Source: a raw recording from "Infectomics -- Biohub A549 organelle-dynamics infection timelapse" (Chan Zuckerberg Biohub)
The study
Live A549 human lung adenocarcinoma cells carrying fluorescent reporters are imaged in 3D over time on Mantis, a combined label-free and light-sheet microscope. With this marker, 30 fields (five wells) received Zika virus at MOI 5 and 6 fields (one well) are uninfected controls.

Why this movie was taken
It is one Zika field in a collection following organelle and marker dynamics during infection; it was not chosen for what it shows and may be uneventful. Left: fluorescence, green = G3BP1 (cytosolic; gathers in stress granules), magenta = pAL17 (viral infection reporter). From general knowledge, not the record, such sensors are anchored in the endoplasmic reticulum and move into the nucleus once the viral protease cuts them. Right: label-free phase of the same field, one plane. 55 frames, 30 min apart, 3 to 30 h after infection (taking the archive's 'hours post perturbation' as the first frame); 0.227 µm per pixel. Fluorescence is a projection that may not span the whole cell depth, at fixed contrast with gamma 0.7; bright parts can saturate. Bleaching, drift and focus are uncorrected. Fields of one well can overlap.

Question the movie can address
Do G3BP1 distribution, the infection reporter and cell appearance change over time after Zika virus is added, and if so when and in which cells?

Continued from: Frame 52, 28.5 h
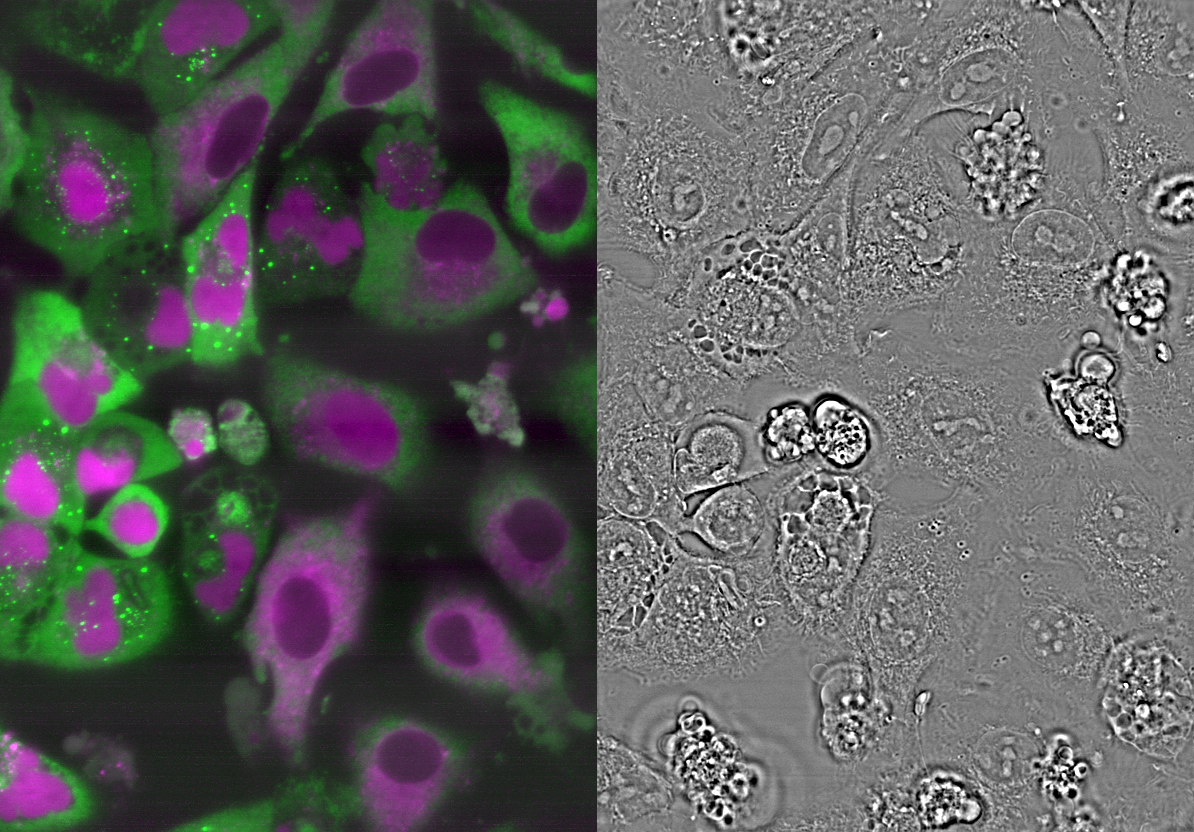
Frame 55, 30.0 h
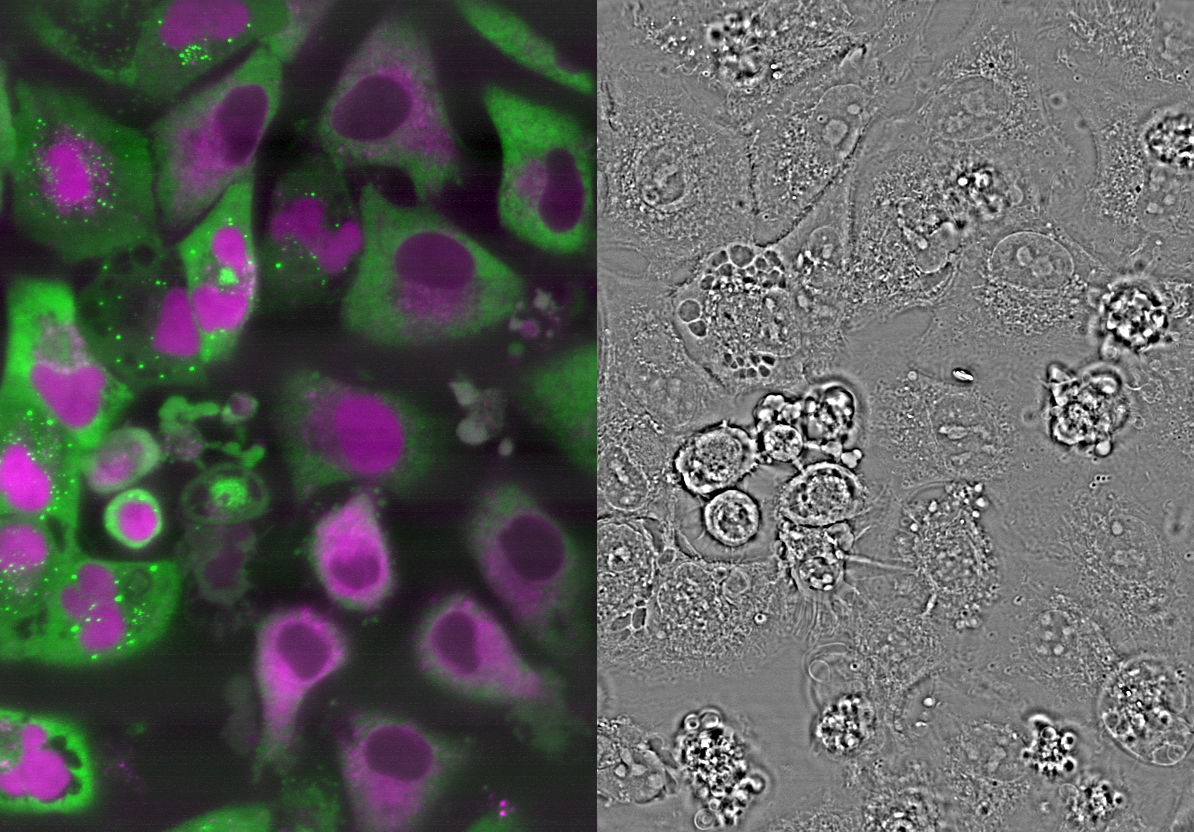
Division and death now run side by side, split by reporter state. The dim-nucleus cell in the lower centre rounds up with its nucleus dissolved at 29 h, is splitting by 29.5 h and has two daughters with dim nuclei at 30 h, so cells with little protease activity still cycle.

The narrow pair beside the small rounded cells collapses unevenly. Its lower cell shrinks by 29 h, then loses its nuclear pAL17 and most of its diffuse G3BP1 by 30 h, as if soluble protein leaks through a failing membrane. Its upper cell, whose bright nucleus had already gone by 24.5 h, rounds up at 29 h but still holds a dense, bright G3BP1 patch inside its septate rim. That patch therefore outlasts visible nuclear reporter by more than five hours, which suggests a less mobile assembly, although the boundary between the two cells is hard to follow. The upper of the small rounded cells likewise loses much of its nuclear pAL17 by 30 h; its lower neighbour rounds up but retains it. The blebbing lobed-nucleus cell breaks up by 29 h, confirming its death.

Vacuoles enlarge in the cell beside the narrow G3BP1-rich cell, which again trades many foci for a dense internuclear body. In the central cell, nuclear pAL17 has doubled relative to its surroundings since 26 h, yet it remains spread, without foci or vacuoles, so damage still lags cleavage there.

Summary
In these A549 cells, pAL17 appears to report Zika protease activity by accumulating in the nucleus, while G3BP1 shows how the cytoplasm responds. From 3 to 6 h the cells crawl, ruffle and keep G3BP1 diffuse. Nuclear pAL17 overtakes the perinuclear signal in the first tracked cells by about 8 h, is convincing in several by 9.5 h, and reaches new cells through 28.5 h, fitting staggered replication or secondary infection. One positive cell has G3BP1 foci, probably stress granules, from 10.5 h; from about 13 h many positive cells gather foci and juxtanuclear patches, which wax and wane. Both positive and dim-nucleus cells divide, notably at 16 to 19 h, and daughters at first rebuild their mother's reporter state. Clear spaces, probably vacuoles, appear from 15.5 h at the field edges and become widespread and large by 20.5 to 22.5 h, mainly in strongly positive cells. Death is clear from 15.5 h and frequent after 24 h. Some cells fragment with pAL17 retained; others lose it abruptly, suggesting membrane rupture. At 30 h, dim-nucleus cells remain spread with diffuse G3BP1, and one has just divided.

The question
Partly answered. All three readouts change: nuclear pAL17 from about 8 h, G3BP1 foci from 10.5 h in one cell and 13 to 14 h in many, vacuoles from 15.5 h, and death mainly after 24 h. Compare 3 h (baseline), 9.5 h (pAL17 first), 17.5 h (foci and patches), 22.5 h (vacuoles) and 30 h (widespread death). Changes concentrate in pAL17-positive cells, though positive cells may lack foci or vacuoles, as the central one does at 30 h. In two uninfected fields of the same experiment, sampled nuclei stay dimmer than their perinuclear signal (ratios 0.3 to 0.9) to the end, no comparable G3BP1 foci or large septate vacuoles appear, and only isolated cells die; a Zika field from another well shows the same sequence as this one. That links the changes to infection of the culture, but all controls come from one well, and without viral staining or a granule marker it cannot show that virus caused each change in each cell.

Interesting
Reporter cleavage comes before G3BP1 condensation, with a variable delay: about four hours in the large spread cell (22 to 26 h), near zero in the narrow bottom cell. Viral RNA sensing or ER stress may need to build up. The order is well supported in the cells followed; the cause is a guess. Test with staining for phosphorylated eIF2α and an inhibitor of the stress response.

G3BP1 foci and the juxtanuclear patch often trade places, as in the lower G3BP1-rich cell (15.5 to 22 h) and the narrow cell (23 to 30 h). They may exchange one protein pool, with the patch near viral replication sites, which form an aggresome-like cluster in Zika-infected A549 cells (PMC13288479). The alternation is clear; exchange and identity are moderately and weakly supported. Test with photoactivatable G3BP1 and dsRNA, NS3, vimentin and TIA1 staining.

Vacuoles enlarge, apparently fuse and sometimes refill; one cell carried them for about six hours before dying, another refilled within about an hour. Swollen ER could explain this, but shrinking may also reflect cell rounding. I am fairly sure they are intracellular, unsure of their source. Test with ER, lysosome and plasma-membrane markers, vacuolation inhibitors and a permeability dye.

